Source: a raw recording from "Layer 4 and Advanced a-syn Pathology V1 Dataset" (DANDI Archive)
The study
Alpha-synuclein preformed fibrils, which seed Lewy-like aggregates, were injected into mouse primary visual cortex (V1). Neuronal calcium was then imaged in vivo, in layer 4 at 3-6 months and in Thy1-jRGECO1a mice at an advanced stage (11-13 months).

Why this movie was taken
It is a visual stimulation run (labelled DG, read as drifting gratings) in live Thy1-jRGECO1a mouse 1215, 12 months after injection. The file does not say whether this mouse got fibrils or was a control; stimulus times are not stored. Two-photon imaging of jRGECO1a, a red calcium indicator in excitatory neurons, brighter when they fire; it does not label aggregates. Left: fluorescence, fixed contrast. Right: same field, rise above each pixel's 30th percentile in this clip, 0% (black) to +53% (white); fine speckle is noise, embossed edges are tissue motion. 150 frames, 0 to 59.6 s, 0.4 s apart, cut from a longer run (raw frames 205-804 of 1500, 10 per second). Four raw frames averaged per frame, rigidly aligned (up to 5 px) and smoothed, so brief events are blurred. Bleaching not corrected; scale not recorded; view may be rotated or mirrored.

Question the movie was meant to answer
What calcium activity, if any, occurs in this field during the run, where and when?

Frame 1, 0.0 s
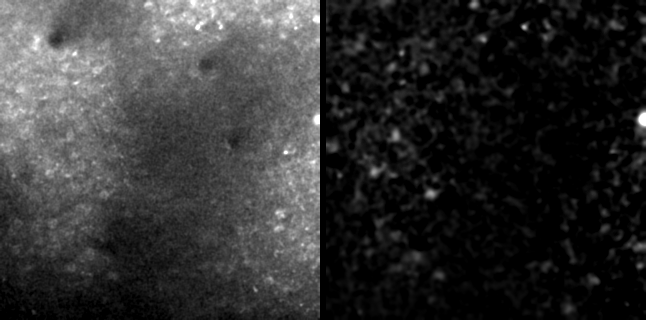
Excitatory neurons of the visual cortex, presumably V1, fill this field. Their jRGECO1a brightens when spikes open voltage-gated channels and calcium enters, then fades as pumps and buffers clear it. In Thy1-jRGECO1a V1 neurons the signal halves in under 0.2 s after the last response peak [PMC6181368], so one short burst here should last little longer than the frame averaging, about a second. Faint rings toward the left are probably cell bodies with indicator in the cytoplasm and little in the nucleus, set in a haze of dendrites and axons. Compact dark spots are probably blood vessels in cross-section, and the broad dim zone probably lies under a larger surface vessel, so darkness there need not mean silent or lost neurons. Small, steadily bright grains could be indicator trapped in lysosomes, as reported for these mice [PMC6181368]; they cannot be read as synuclein aggregates.

In healthy V1, a drifting grating drives the subset of neurons tuned to its orientation and direction. The run can show which cells respond and whether they fire alone or together, though without stimulus times or group identity it cannot test tuning or pathology.

At the opening, activity is sparse. One compact structure at the field's edge, probably a soma cut off by the border, is already far above its own baseline, so its calcium rise began before the clip. A few weaker spots among the left-hand neurons may be modest somatic or neurite calcium, but barely exceed noise; most of the population is near baseline.

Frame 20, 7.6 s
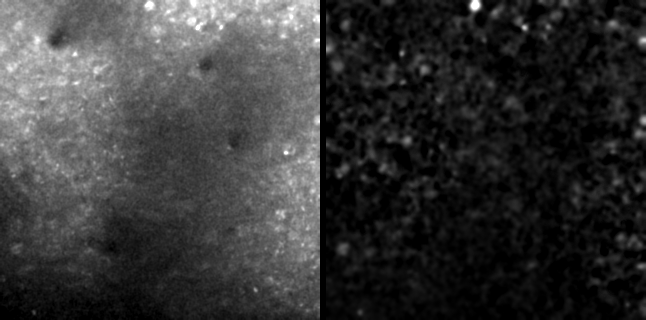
Small sets of neurons fire brief bouts, and some return together about 4 s later. The edge cell's calcium is nearly gone by 1.2 s, as expected once spiking stops and calcium is pumped out. It brightens again at 3.6 s together with two cells near the upper border, then at 7.2-7.6 s, when one of those upper-border cells becomes the strongest signal. Two lower-left somata, one of them beside the lower vessel, fire later, near 4.8 s, so different cells take different moments in the same few seconds. A compact soma near the edge cell rises at 4.0 s, fades by 5.2 s and returns at 6.4 s, so it probably fired two bouts; another cell at the lower left peaks alone near 2.0 s.

A faint haze also lifts, slightly near 4.0 s and by several percent at 7.2-7.6 s. It could be shared input to the neuropil, although the fine structure begins to drift slightly at about 7 s, so focus may contribute. The repeat at about 4 s would fit a stimulus cycle, but without stimulus times evoked and spontaneous firing cannot be separated.

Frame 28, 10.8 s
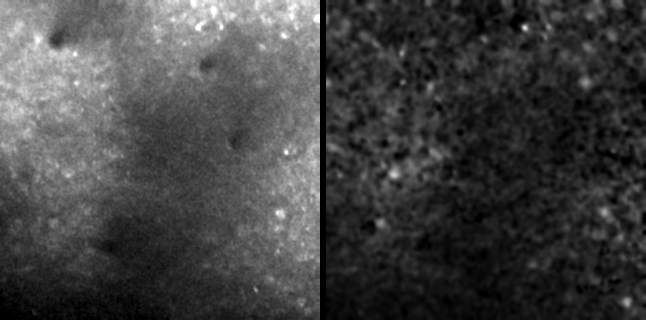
Several neurons in the left-hand group now become active almost together, a wider overlap than before. First, as the upper-border cell's calcium falls toward baseline, the two lower-left somata that fired near 4.8 s fire again at 8.4-8.8 s. Then soma-sized spots rise higher in the group at 9.2 s and are clearer at 9.6 s. They do not follow one time course: the two brightest upper ones have largely faded by 10.4 s, while a lower one grows from a faint arc into the strongest signal at 10.4 s and is declining by 10.8 s. That fits separate spike bouts with staggered ends, perhaps driven by shared input such as a grating or a change in arousal.

The surrounding haze also lifts from 9.2 s, by about 10% of the 8.4 s level at 10.8 s and by a similar fraction in bright and dim tissue. That evenness fits neuropil calcium. The rings have also blurred and streaks with dark pits appear, so the tissue probably shifted slightly in depth as well. The faint spots at 10.8 s are therefore uncertain; the compact transients at 9.6 and 10.4 s are more convincing.

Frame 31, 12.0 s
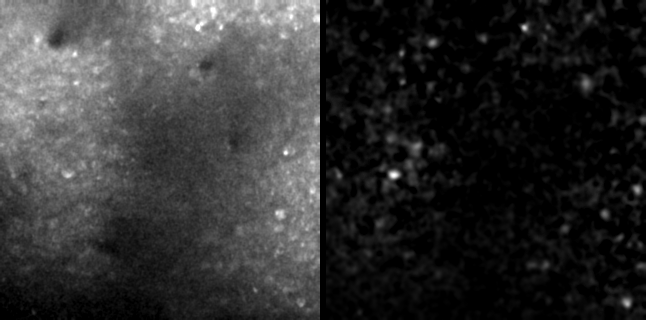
One neuron in the left-hand group fires a sustained bout, while nearby cells join more weakly and finish sooner. It is the lower soma that led at 10.4 s: its signal climbs again from 10.8 to 11.6 s and stays strong at 12.0 s, when a bright crescent of cytoplasm stands out. A rise over several frames suggests continuing spikes adding calcium faster than pumps remove it. Neighbouring patches just beside it peak near 11.6 s and are falling by 12.0 s, so the group overlaps without being synchronized. Across the dim zone, a few right-hand cells are also raised, the lowest peaking at about 11.6 s, so activity is distributed but still sparse.

The haze peaks near 11.2 s and drops about 8% by 12.0 s. The rise and fall take nearly the same fraction of bright and dim tissue, so fading neuropil calcium is the better explanation; a small return of focus can account for the fine structure sharpening. Several spots I called uncertain at 10.8 s outlast the haze, making true calcium signals more likely; the tiny ones that coincide with steadily bright grains may still reflect motion.

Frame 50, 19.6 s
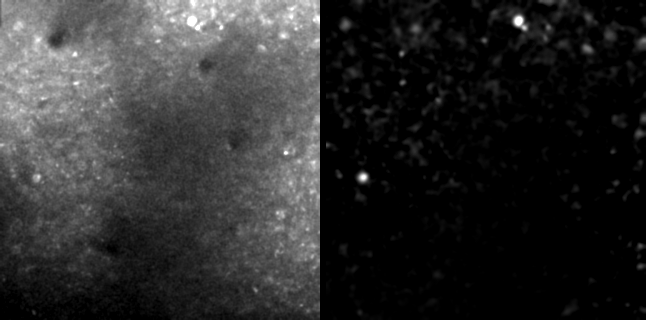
The active set of neurons changes while most cells stay near baseline, and diffuse activity now pulses about every 4 s. The left-hand neuron that held its bout at 12.0 s is back near baseline by 13.2 s, so spiking ended and its calcium was cleared. An upper-right neuron then takes over: raised at 13.2 s, strong at 14.4 and 16.0 s, weaker at 17.2 s, strong again at 18.4 s and fading by 19.6 s. That is far longer than the indicator's decay, so it probably fired repeatedly. A neighbour rises more weakly at 13.2, 17.2 and 18.4 s.

Near 15.2 s the haze rises about 8% and falls about 10% by 16.4 s, while the right-edge cell and several others brighten briefly. Earlier lifts at 7.2 and 11.2 s and a smaller one at 19.2 s fit the same spacing, and the edge cell also fired near 3.6 and 7.4 s. Fine structure stays steady, so this is probably shared input to neurons and neuropil, perhaps a grating cycle.

At 19.6 s two widely separated neurons peak together: a soma near the upper border, weakly raised at 16.0-17.2 s, and a left-hand soma, distinct from the 12.0 s cell, that was silent at 18.4 s. Shared input or chance could explain this pairing. Two tiny spots over bright grains stay raised throughout, unlike spike-driven transients, so they are not counted as firing.

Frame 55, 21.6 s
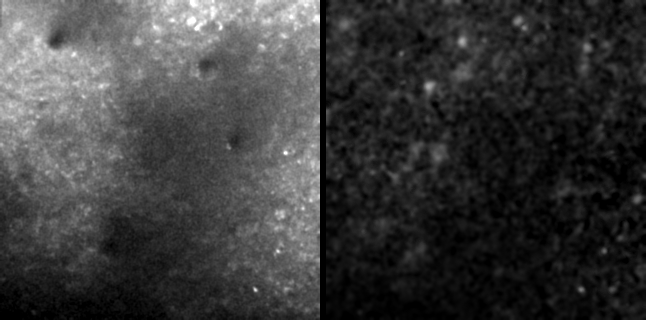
The two neurons that peaked together now part ways, which weakens the case for one shared input timing both. The left-hand soma drops steeply by 20.0 s and is almost at baseline by 20.4 s, as expected when a brief burst ends and its calcium is cleared. The upper-border soma declines more slowly, staying raised through 21.2 s and faint at 21.6 s, so it probably kept firing a little longer. At 20.4 s the diffuse signal reaches its lowest level so far, about 10% below 18.8 s, in bright and dim tissue alike. The near-blank field is thus partly a drop in the shared haze and not simply silent somata. A small upper-right soma, already weakly raised, strengthens at 20.8-21.2 s before the haze builds, making a modest calcium rise plausible.

By 21.6 s haze has risen about 18% from that trough, again by the same fraction in the dim zone as elsewhere, which fits widespread neuropil calcium. At the same time fine texture blurs, the two upper-left grains dim while lower-right grains brighten, so the tissue is also shifting in depth. The new soma-sized patches at 21.2-21.6 s may be cells firing or simply entering focus.

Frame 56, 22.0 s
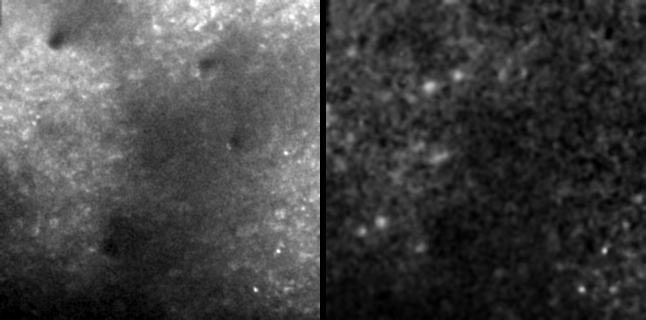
The most convincing activity now is in one left-hand neuron beside the dim zone. Its compact signal, already raised at 21.6 s, is slightly stronger and fuller at 22.0 s, which fits calcium still entering during a continuing bout. A second compact spot sharpens just beside it, and two soma-sized spots appear together at the lower left, where there was almost no signal 0.4 s earlier. These could be neurons starting to fire, perhaps on shared input, but one frame cannot show that.

The tissue is also still moving. Several round cell bodies near the upper border, distinct at 21.6 s, blur or vanish together, and their signals drop almost to baseline faster than calcium clearance alone would readily explain. The patch lower in the left-hand group narrows from a diffuse blob into an oblique streak, and the left-hand haze grows mottled with dark pits. A depth shift probably swapped which cells are in focus, so the upper patches at 21.6 s should not be counted as firing.

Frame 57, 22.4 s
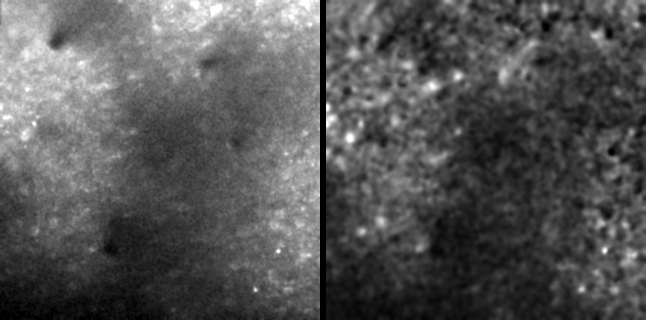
Two things now happen at once: the tissue is displaced more strongly, and diffuse fluorescence climbs across the whole field. At the far left, small grains sharpen in the fluorescence exactly where the strongest new rises appear. On the opposite side a steadily bright grain nearly disappears, leaving a dark pit. Opposite changes within 0.4 s fit a depth shift or tilt, perhaps as the mouse moved, so the sharp new spots cannot be counted as firing.

The broad haze is different. It is about 30% above the 20.4 s trough, and it has risen by the same fraction in bright and dim tissue. A depth shift trades bright structures for dark ones locally and would not readily lift everything alike, so neuropil calcium has probably risen across the field. In other work arousal and running increase V1 responses [PMC6562203]; whether this mouse moved is a guess.

The two compact spots beside the dim zone hold their place and remain bright through this change, which modestly strengthens the case that calcium is still raised in those neurons. The lower-left pair persists but weakens, so a brief bout or passing focus is likelier than sustained firing. The new oblique streak near the upper vessel is probably a displaced process or vessel edge.

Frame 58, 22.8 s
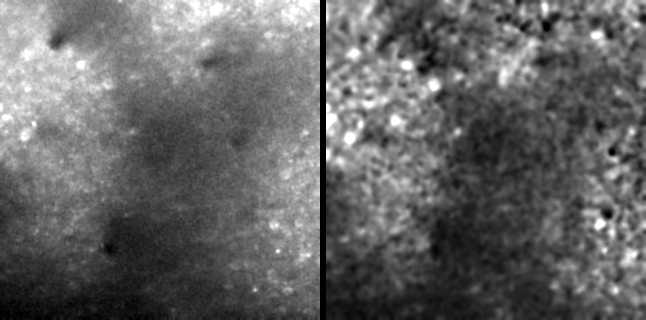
A different layer of cell bodies has probably moved into focus, so the many neurons brightening together need not be firing together, although diffuse activity does seem to be rising. Five or so soma-sized spots in the left-hand group, already faintly or moderately raised at 22.4 s, strengthen and round up while holding their lateral positions. The clearest, near the upper-left vessel, now stands out as a filled, round body in the fluorescence too. Across the dim zone, another round body sharpens beside a dark pit while the two steadily bright lower-right grains dim. Calcium entry would not dim those grains, so further depth displacement is the simplest explanation for these compact changes.

Displacement does not as easily explain the haze, now nearly 40% above the 20.4 s trough by almost the same fraction in bright and dim tissue. A coincident rise in neuropil calcium, perhaps linked to arousal, is therefore likely, though the brightness of this newly focused layer at rest is unknown.

Of the two compact spots beside the dim zone, one grows and rounds while the other fades. That weakens my case for sustained calcium in both, since the growing one may also be coming into focus. The lower-left pair has lost its signal, from calcium clearance or from leaving focus.

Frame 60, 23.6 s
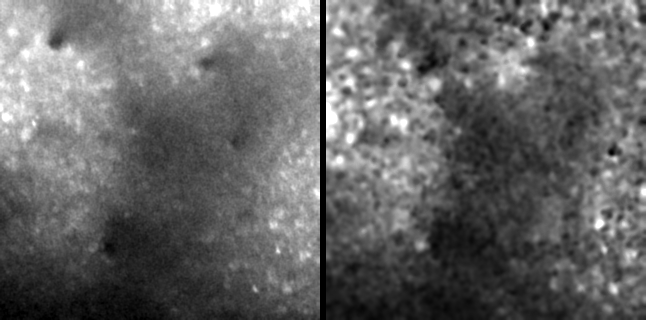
The layer of neurons now in view holds fairly steady to 23.2 s, then shifts again, so changes in single spots are hard to credit to firing. Diffuse fluorescence peaks at 23.2 s, about 40% above the 20.4 s trough in bright and dim tissue alike, and begins to fall by 23.6 s. The even fraction fits a field-wide rise in neuropil calcium that is now subsiding. The round bodies in the left-hand group keep their positions and strength at 23.2 s. By 23.6 s the one near the upper-left vessel has shrunk and the one beside the dim zone has faded markedly. Calcium clearance is fast enough to explain this. However, the lower-right grains smear into short streaks in that frame, and a dark pit beside one fills in, so displacement is at least as likely.

In the middle of the left-hand group, a second spot brightens against an already bright soma at 23.2 s, while its neighbours barely change. By 23.6 s the two separate into distinct spots, which could be adjacent neurons or parts of one cell. The soma beside the lower vessel, which fired near 4.8 and 8.4 s, was already partly raised at 22.4 s and strengthens again at 23.6 s; firing or focus could explain it. The oblique streak has become a diffuse patch, consistent with tissue displacement.

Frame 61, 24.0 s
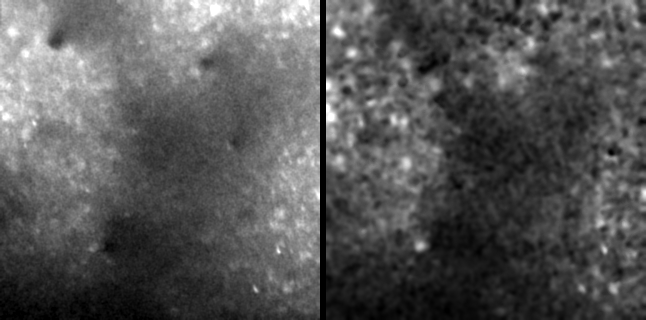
Two neurons now stand out as probably firing, because their signals rise while nearly everything around them falls. The soma-sized spot beside the lower vessel, which I could not separate from a focus change at 23.6 s, becomes brighter and rounder. Lower in the left-hand group, a diffuse patch condenses in place into a compact soma-sized signal. Calcium entry during a spike bout fits both, although sharper focus could also make the second one look more compact.

Elsewhere the haze falls across the whole field, by a similar fraction in bright and dim tissue, which fits neuropil calcium being cleared. The tissue is moving back only part of the way: the fine structure now resembles the layer crossed near 22.0 s far more than the one in view before 21 s. The paired spots in the mid-left group weaken by similar amounts without moving, so shared calcium clearance or defocus could explain them, and my case for separate firing there is not strengthened. The two upper-left spots over bright grains persist and remain likely motion signals.

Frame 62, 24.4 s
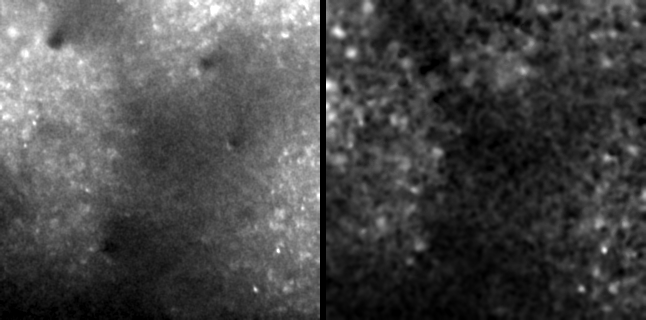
Diffuse activity keeps subsiding and most left-hand neurons fall back together, while one soma-sized spot at the edge of the dim zone brightens against that trend. It was only faint there at 24.0 s and has not moved sideways, so a new spike bout is plausible, although this cell may also be returning to focus.

My two candidates from 24.0 s both decline. The neuron beside the lower vessel dims in place, which fits a brief bout ending and calcium being cleared. The lower left-hand signal dims and loosens into a diffuse patch, so its compact shape was probably partly a matter of focus, and I was too confident in calling it firing.

The tissue is coming to rest at a new depth near that of 22.0 s, with the earlier layer not recovered: the lower-right grains sharpen from streaks into points. The haze thins evenly but remains about 12% above its 18.8 s level, so neuropil calcium has probably not yet returned to baseline. A small spot low in the left-hand group brightens as a fine grain there sharpens, so it is probably motion. The paired mid-left spots keep fading together.

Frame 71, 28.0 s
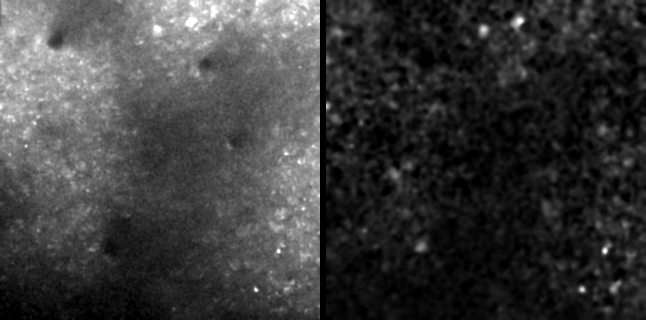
With the tissue at rest in its new plane, individual neurons again fire brief bouts, several of them overlapping. The soma at the edge of the dim zone that I called plausible at 24.4 s peaks at 24.8 s and nearly fades by 25.6 s, so calcium entry now looks likelier than focus. A right-hand and a lower-left neuron stay active from 24.8 to 25.6 s, then subside.

A neuron on the upper edge of the left-hand group appears by 25.6 s and holds through 26.8 s. Two somata inside the dim zone, one already faint at 25.6 s, are strong at 26.4 s. All three fade by 27.2 s, fitting calcium clearance after overlapping bouts, perhaps from shared drive. They also show that neurons in this dim region still fire.

The diffuse signal stays about 11% above its 18.8 s level until 27.6 s, then falls at 28.0 s in bright and dim tissue alike. Fine structure is steady, so raised neuropil calcium outlasting the displacement explains this better than focus.

By 28.0 s two upper-border neurons are strongly raised. The soma beside the lower vessel also brightens again in its old place, supporting real activity there at 24.0 s. Most of the population is near baseline.

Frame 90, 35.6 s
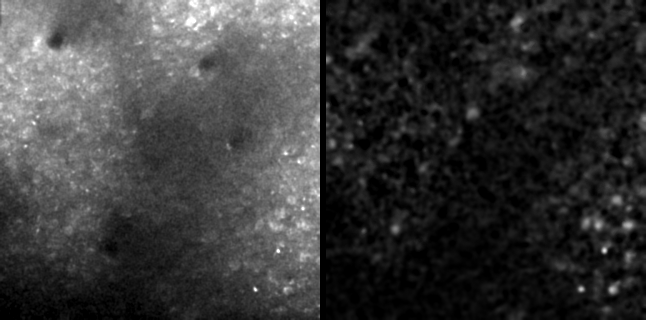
Neurons keep firing in small, changing sets, and by 35.6 s a local cluster on the lower right becomes active together. The soma beside the lower vessel peaks at 28.8 s, overlapping with a left-hand and a right-hand neuron; it is gone by 30.4 s and returns faintly at 33.2 s, its repeated rises in one place fitting separate bouts. An upper-right neuron fills brightly at 30.4 s, dips at 32.0 s, recovers by 33.2 s and is quiet at 34.4 s, so it probably fired twice. In the left-hand group, one soma is raised at 29.2-30.4 s and a different one at 32.0 s, when the right-edge cell is also strong.

At 34.4 s nearly the whole population is at baseline. By 35.6 s several lower-right cell bodies rise, including a pair already raised at 32.0 s, plus a soma in the dim zone. The haze also lifts a little near 35.2 s, and fine structure stays steady, which favours shared input reaching somata and neuropil over a focus change. This lift falls about 4 s after smaller ones near 27.2 and 31.2 s, continuing the earlier spacing. The persistent grain signals nearby still should not be counted as firing.

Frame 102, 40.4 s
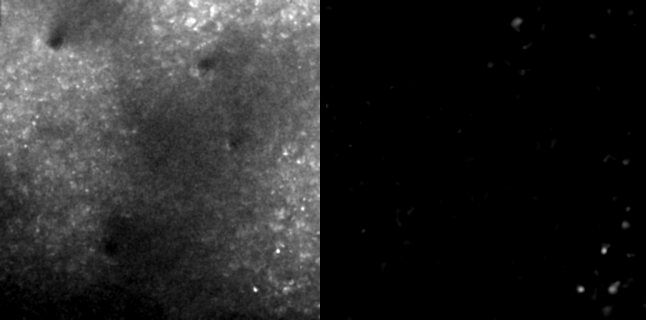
Neurons again hand activity on in small groups, and diffuse activity then drops across the whole field. Most of the lower-right cluster and the soma in the dim zone have faded by 36.4 s, fitting calcium clearance after a short burst. A soma beside the lower vessel, the one seen earlier, then fires for at least 0.8 s, strong at 36.4 and 37.2 s and gone by 38.0 s. A neuron near the upper vessel rises at 37.2 s, is strong through 38.0 s and fades by 38.8 s. An upper-right soma is raised from 38.0 to 38.8 s. Near 39.2-39.6 s the haze lifts and several scattered cells join, including two at the upper border and one on the left.

By 40.4 s the diffuse signal has fallen about 15% from 39.2 s, by nearly the same fraction in bright tissue and the cell-poor dim zone. Stray light would add the same amount everywhere and not the same fraction, and a laser or detector drop would also dim the steady lower-right grains, which keep their own brightness. A fall in neuropil calcium is therefore the likeliest cause, as a shared input ends. The 39.2 s peak continues the 4 s spacing. One upper-border soma still stands out, so its calcium is probably still raised.

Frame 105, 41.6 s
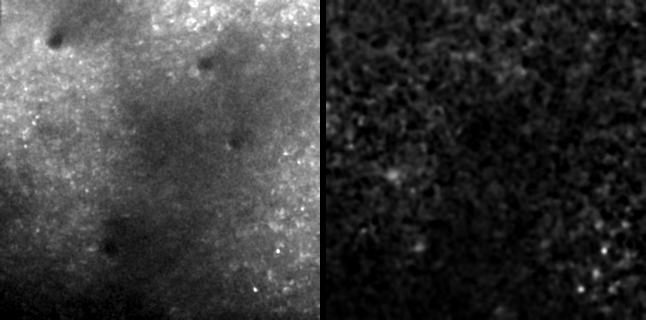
Two left-side neurons probably fire as diffuse activity recovers from its dip. The soma beside the lower vessel, active several times before, is raised again in its usual place at 41.2 s and holds through 41.6 s. A neuron low in the left-hand group goes from a diffuse patch at 41.2 s to a compact, brighter signal at 41.6 s. This fits calcium entering during a bout. The dip may have hidden their onsets, so their near-coincidence is weak evidence for shared drive.

The upper-border soma has mostly faded by 40.8 s, before the haze recovers, and does not stand out afterward, so its spiking probably ended and calcium was cleared. A small lower-right spot appears by 41.2 s beside the persistent grains and could be activity or motion.

The haze climbs back after 40.8 s in bright and dim tissue together, with fine structure steady. That fits shared input returning to the neuropil better than a light-source, detector or focus change. In other work, V1 neuropil responds to gratings more reliably than neighbouring somata and coherently over at least 200 micrometres [PMC5519560], so a stimulus cycle is a plausible driver.

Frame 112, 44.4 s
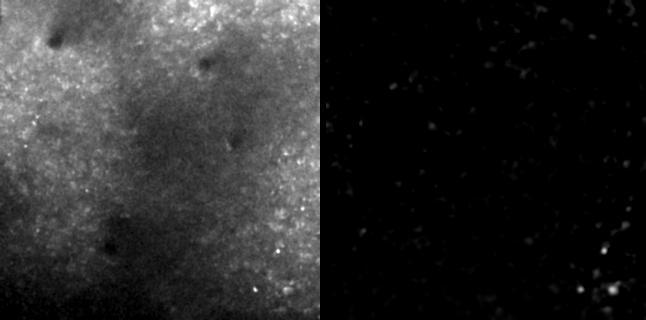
Several neurons fire in an overlapping bout near 43.2 s, after the two left-side cells finish theirs. The soma beside the lower vessel is already near baseline at 42.0 s, and the low left-hand soma turns diffuse before vanishing by 42.4 s, which fits calcium clearance. An upper-border neuron is then raised at 42.4-43.2 s and fades by 43.6 s. By 43.2 s two or more upper left-hand cells, a soma at the edge of the dim zone, another inside it and one at the right border are also raised. Fine structure stays steady, favouring calcium entry, perhaps from shared input. The right-border cell and the dim-zone cell have fired before at a similar spacing, in multiples of about 4 s.

The signals end in sequence: the dim-zone edge soma outlasts most left-hand cells, while a lower-right soma, clear from 43.2 s, still stands out at 44.4 s.

By 44.0-44.4 s the diffuse signal falls again, by about 8% and by a similar fraction in bright and dim tissue, about 4 s after the previous trough. Neuropil calcium falling between cycles of a shared input, possibly the gratings, would explain this; the drop also hides weaker somatic signals and makes these declines look too abrupt.

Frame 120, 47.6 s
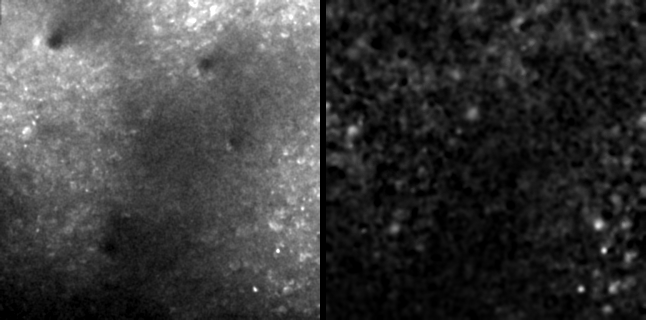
Several widely separated neurons begin an overlapping bout after a quiet stretch. The lower-right soma that outlasted the 43.2 s group dims to a faint signal by 45.6 s, as expected while calcium is cleared, and most of the field stays near baseline through 46.4 s, apart from a weak rise in the soma beside the lower vessel near 45.2 s. By 47.2 s a far-left soma beside the bright grains, one at the edge of the dim zone, one low in the left-hand group and a brighter one above the lower-right grains are raised. All four hold their places and most strengthen by 47.6 s, fitting calcium still entering; the far-left cell also fills in as a bright body in the fluorescence. The right-edge cell joins weakly. The earlier lower-right soma re-brightens at 46.4-47.2 s, then weakens, so it probably fired again.

The lower-right grains and other fine structure stay steady, which favours shared drive over a shift. The haze grows by about 4% from 46.4 to 47.6 s, probably as neuropil joins. The group at 47.6 s comes about 4 s after the one near 43.2 s and includes the same dim-zone and right-edge cells, as repeated input on that cycle would produce. The haze had already recovered by 44.8-45.2 s, before any strong new somatic firing.

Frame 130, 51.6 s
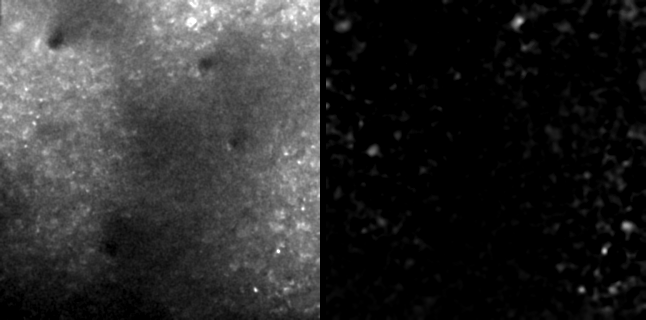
Neurons hand activity on again: most of the group raised at 47.6 s is no longer distinct by 48.4 s, consistent with calcium clearance, and diffuse calcium falls about 7% at the same time. Different cells then take over. One left-hand soma is raised at 48.4-48.8 s and gone by 49.6 s, while the soma beside the lower vessel is briefly raised at 48.0-48.4 s. A right-hand soma stands out from 48.8 to 49.6 s. At 50.4 s two others appear, one near the upper edge of the dim zone and one in the left-hand group. Both strengthen by 50.8 s, but only the left-hand cell clearly remains at 51.6 s, so their bouts overlap without ending together. By then an upper-border soma is strong and filled in the fluorescence, as expected from calcium entry; a cell in that place also fired near 28, 40 and 43 s.

Field-wide dips now recur roughly every 4 s, near 40.4, 44.4, 48.4 and 51.6 s, like earlier ones near 16 and 20 s. Each takes a similar fraction of bright and dim tissue while the steady grains do not follow. That pattern makes neuropil calcium, rising and falling with a repeated input such as the gratings, likelier than a light source. Different somata fire at different points of the cycle, so turn-taking and shared timing coexist.

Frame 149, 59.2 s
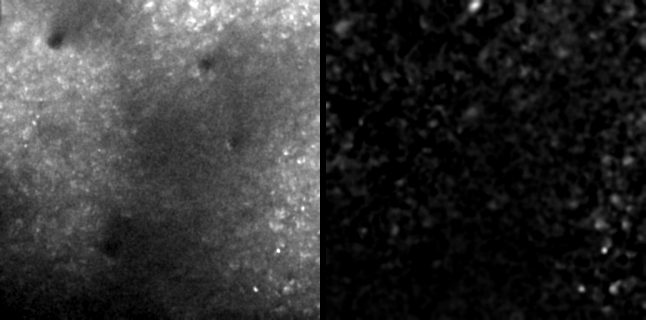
Different neurons keep firing in short, scattered bouts to the end of the clip, with several returning to earlier places. The soma beside the lower vessel brightens at 52.0-52.4 s, drops by 53.2 s, returns at 54.0-54.8 s and rises weakly at 56.8-57.2 s, so it probably fired repeatedly, as it did earlier. The upper-border and left-hand somata from 51.6 s no longer stand out in their old places by 53.2 s, consistent with calcium clearance. At 52.8 s one soma inside the dim zone and another toward the right are raised; both have largely faded by 54.0 s.

At 58.0 s almost no soma stands out. A cell near the upper vessel, where one fired at 37.6 s, is briefly raised at 58.4-58.8 s. By 59.2 s an upper-border neuron, in the place active at 3.6, 7.2 and 39.6 s, is strongly raised, and several lower-right somata brighten modestly, perhaps sharing input. Their local contrast favours calcium entry.

The lower-right grain signals persist throughout, as expected from a lasting change of plane and not from spiking. Haze at 52.4-52.8 s and 59.2 s reaches the dim zone, probably as neuropil calcium. The diffuse pulses are weaker from 55.2 to 58.0 s, though a trough near 56 s still fits the 4 s spacing.

